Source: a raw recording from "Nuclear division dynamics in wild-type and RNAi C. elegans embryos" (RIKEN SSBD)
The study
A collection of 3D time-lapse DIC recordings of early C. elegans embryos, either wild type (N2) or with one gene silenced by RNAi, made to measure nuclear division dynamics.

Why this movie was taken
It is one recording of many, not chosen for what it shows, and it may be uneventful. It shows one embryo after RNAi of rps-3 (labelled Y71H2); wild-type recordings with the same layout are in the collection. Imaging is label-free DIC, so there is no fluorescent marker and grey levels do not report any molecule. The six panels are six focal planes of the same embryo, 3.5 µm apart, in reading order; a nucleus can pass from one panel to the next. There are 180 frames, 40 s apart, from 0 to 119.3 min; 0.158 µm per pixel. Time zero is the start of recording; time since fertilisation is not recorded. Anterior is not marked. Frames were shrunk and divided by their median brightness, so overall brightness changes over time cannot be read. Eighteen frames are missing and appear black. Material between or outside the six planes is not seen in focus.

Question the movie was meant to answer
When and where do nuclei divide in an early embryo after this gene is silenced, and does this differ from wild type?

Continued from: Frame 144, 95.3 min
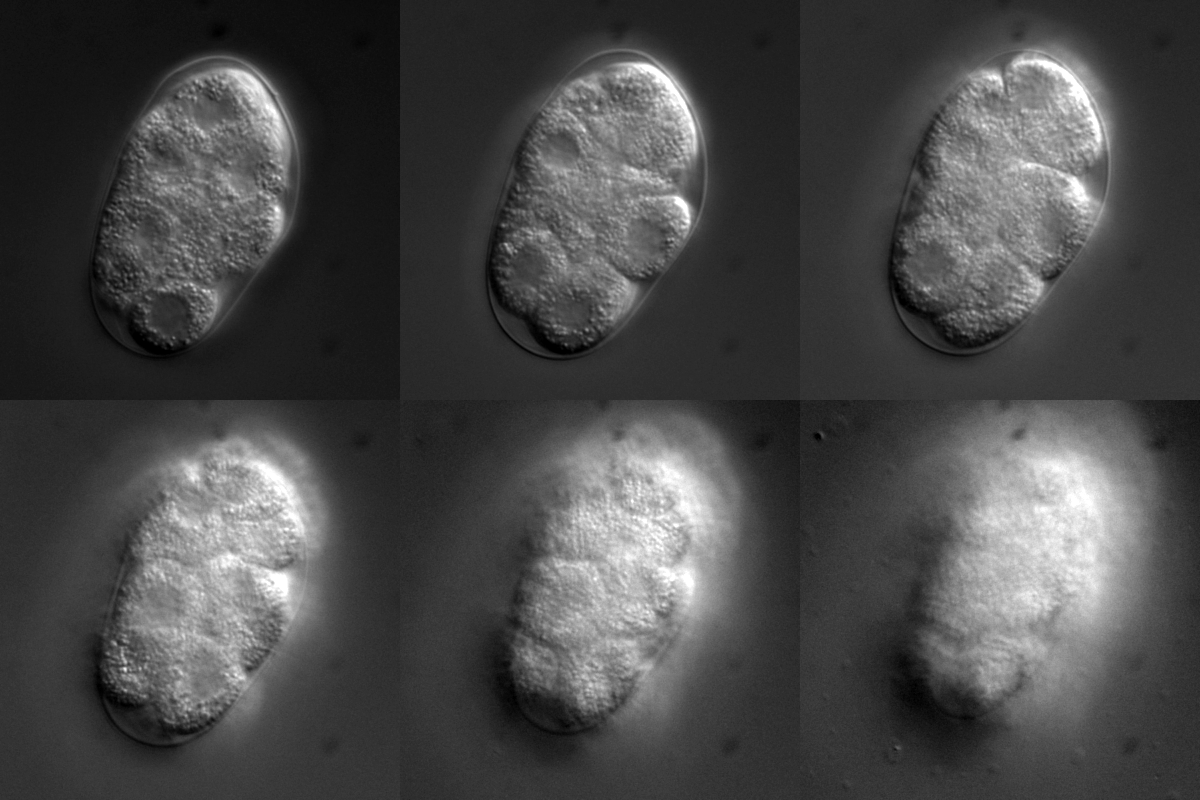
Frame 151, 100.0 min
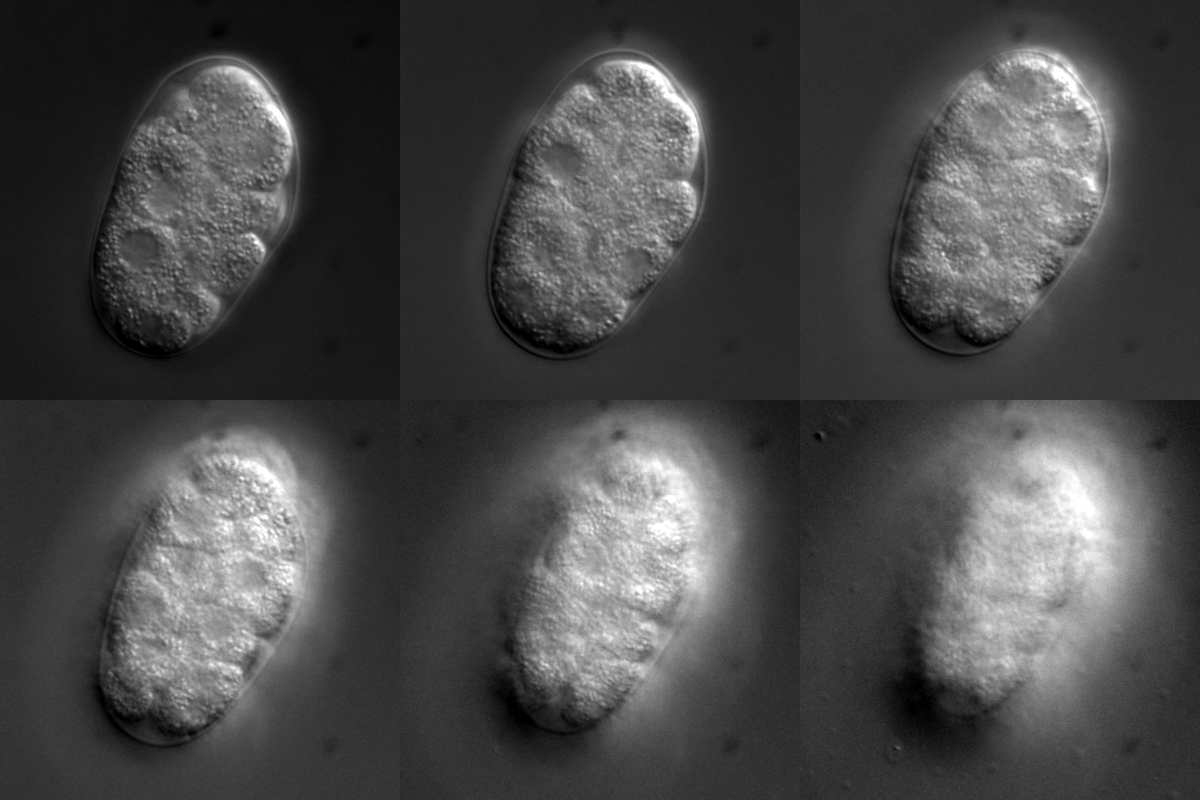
The AB-derived cells, which were still in interphase while the posterior cells divided, have now apparently entered mitosis and cleaved. The flank nucleus is still visible in the second plane at 95.3 min but fades by 97.3 min. The cell's single bulge is then cut by clefts, leaving separate lobes by 98.6–100.0 min, one with a small new clear nucleus. The anterior-tip nucleus flattens and loses its outline over 96.6–98.6 min, and a notch splits the tip in deeper planes by 99.3 min. A third nucleus beside it fades over the same minutes, so this is a nearly synchronous AB round. It comes about 24 min after the previous one, though sister pairs remain uncertain.

Between 97.3 and 98.6 min the anterior cells abruptly fill the gap at their end of the shell in the upper planes, probably because elongating and cleaving cells push outward. Posteriorly, the tip cleft flattens and round nuclei appear in the third plane, indicating that the earlier division there is complete. A nucleus on the MS flank becomes sharp in the first plane and stays intact, as expected of an MS daughter out of step with AB. Staggered division continues, with no clear rps-3 arrest.

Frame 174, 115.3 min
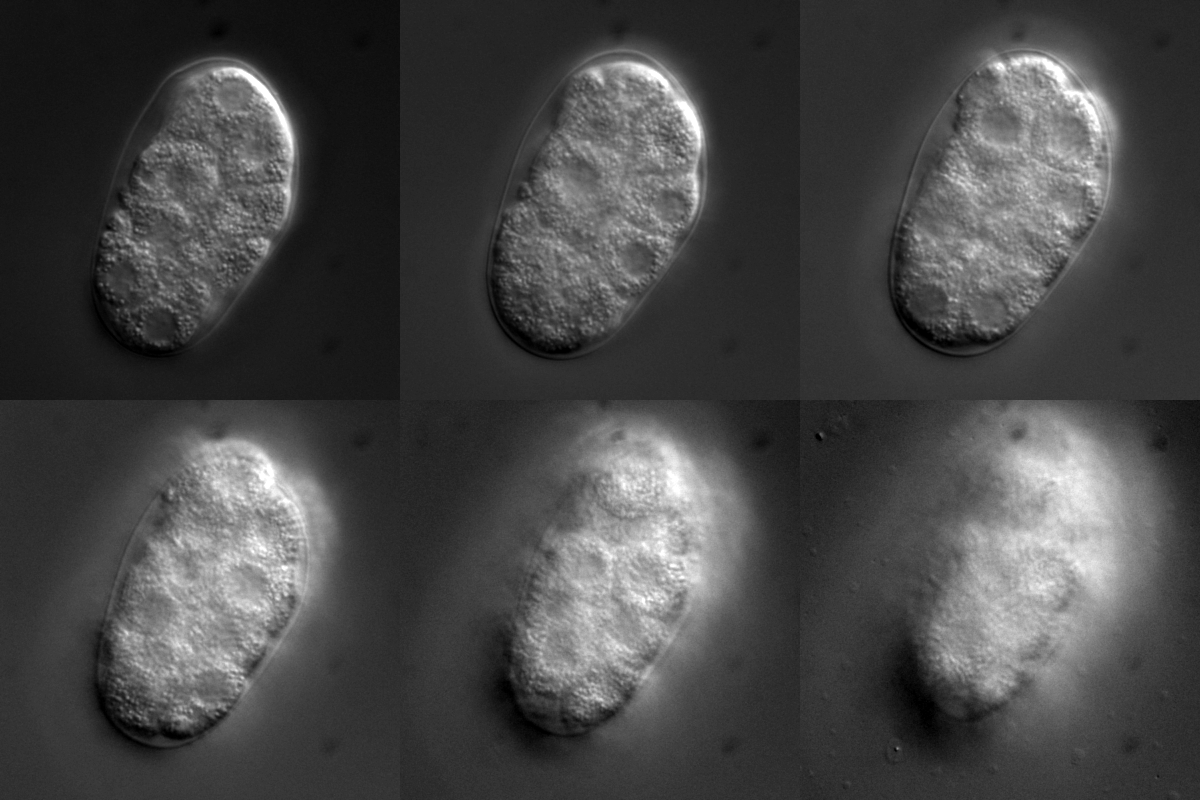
Most cells are back in interphase and growing nuclei, while a cell on the MS flank that lagged behind the AB round now goes through mitosis. Its nucleus in the first plane is still large and sharp at 105.3 min. By 108.0 min the nucleus has lost its outline, and the cell has rounded up behind a flank notch. From 112 min a smaller, fainter nucleus lies there with lobes and clefts alongside, so it has probably cleaved, though I cannot pair the sisters. Its position and its timing, about 26 min after MS breakdown, suggest MSa. In wild type the MS daughters' cycle lasts about 22–24 min (PMC4152275).

The anterior-tip split is confirmed: its notch becomes a straight boundary by 105–108 min, and the third plane shows a nucleus on each side at 115.3 min. The flattened tip suggests that cortical tension has fallen and adhesion has spread this contact.

Posterior nuclei sharpen and enlarge, with two side by side in the third plane. Another nucleus on the posterior part of the MS flank stays intact throughout, as expected if it belongs to an E daughter, whose cycle is long. From 108 min, cells and nuclei also become clearer in the fifth plane, while upper posterior cells withdraw from one flank. This probably reflects cells repacking in depth, although focus drift could contribute. Division continues, with no rps-3 arrest.

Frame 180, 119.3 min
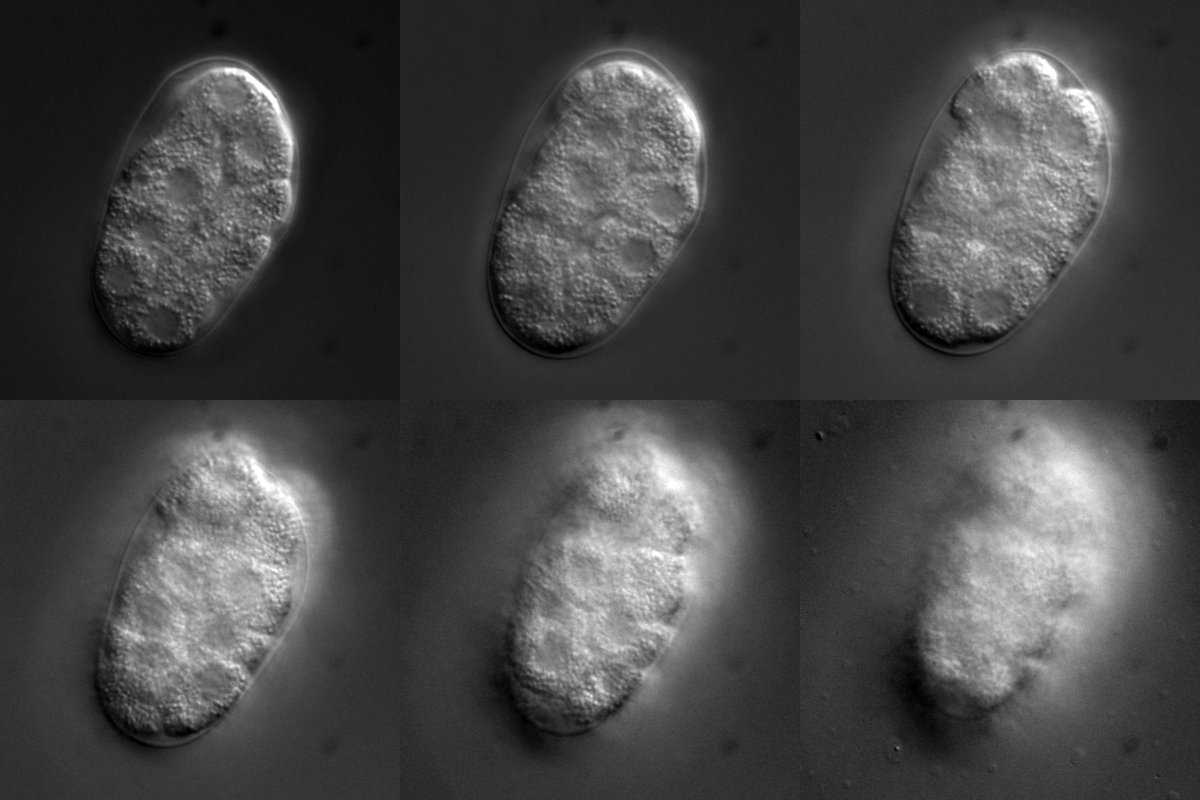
The embryo ends the recording mostly in interphase, with no new round of breakdown clearly under way. In the third plane, the two large posterior nuclei lying side by side become a little less crisp at 119.3 min, but both stay smooth and in place, so envelope breakdown is not shown. The cleft in the surface between the posterior cells deepens at the same time, as rounding before mitosis could do, although repacking of cells at that end would look similar. They lie where E and C descendants are expected, so they are probably not AB cells.

The nuclei on either side of the anterior-tip boundary, probably AB-derived, are also intact, about 22 min after the last AB breakdown. The AB cycle before it took about 24 min, and wild-type AB cycles lengthen as development proceeds, so a new AB round is not yet overdue. The nucleus attributed to an E daughter persists as well. In wild type Ea and Ep cycle for about 40–42 min, far longer than the MS daughters (PMC4152275).

The lobes along one flank of the first plane smooth out, probably as tension falls and adhesion spreads contacts after recent cleavages. Staggered division has therefore continued after rps-3 RNAi up to this point, with P1-derived cells lagging behind AB cells in the normal order.

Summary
A worm embryo turns polarity into cell pattern through spindle placement, unequal division and staggered cell cycles inside a confining eggshell. This zygote forms a pseudocleavage furrow, which relaxes by 11.3 min as the joined pronuclei start to centre and turn across the long axis. Envelopes break down at about 15–16 min, and cytokinesis (19.3–23.3 min) gives a larger AB at the narrow, anterior end and a smaller P1. AB enters mitosis first (34–35.3 min) and its spindle skews. P1 follows within about 2 min, making a four-cell diamond by 40.7 min. ABa and ABp lose their envelopes at 52–54 min, EMS at 56–56.7 min and P2 at 62–63.3 min. P2 pinches off a small cell at the posterior tip by 66.0 min, giving eight cells. AB descendants then enter mitosis near 71–74 and 95–98 min, with MS (80–82 min), E (83–84.7 min) and probably C (88–90 min) in between, and an MS daughter near 107 min.

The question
The movie answers when and where nuclei divide clearly up to eight cells. Later identities rest on position and timing, because focal gaps and crowding prevent full sister tracing. Order and geometry match two wild-type recordings: AB before P1, then ABa/ABp, EMS and P2. P2 follows EMS by about 6 min here and by about 3.5–4.5 min in those. The pace is slower here: successive breakdowns from zygote to AB to ABa/ABp are about 19 and 18 min apart, against about 16 and 15.5 min in one wild type and 14 and 14.5 min in the other. A second rps-3 RNAi embryo does not repeat this. From loss of the AB nucleus to loss of the P2 nucleus it takes about 21 min, within the wild types' 19–23 min, against about 29 min here. The slowness is therefore not a consistent effect of this RNAi in the recordings compared; temperature, which is not recorded, could explain it. There is no arrest.

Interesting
1. The pseudocleavage furrow disappears within about 1.3 min (10.0–11.3 min), some 4 min before envelope breakdown. Cell-cycle signals may lower contractility. The timing is certain, the cause is a guess. Image labelled myosin with a CDK activity sensor, and delay mitotic entry.

2. AB's furrow starts as a notch on its free side, away from P1, while its spindle skews (37.3–38.7 min). Wild-type AB cells show a similar notch, so this is probably normal. Contact with P1 may hinder ingression, or spindle tilt may bias it. Isolate AB, or remove the shell, and image myosin and membranes.

3. Cycling continues for about two hours despite rps-3 RNAi. Intervals between breakdowns, following AB descendants, are roughly 19, 18, 19 and 24 min. Maternal ribosomes may suffice, or knockdown may be weak. Continued division is certain; the last interval is the least secure. Measure RPS-3 and protein synthesis in these embryos, and trace labelled histone in several embryos of each kind at one temperature.

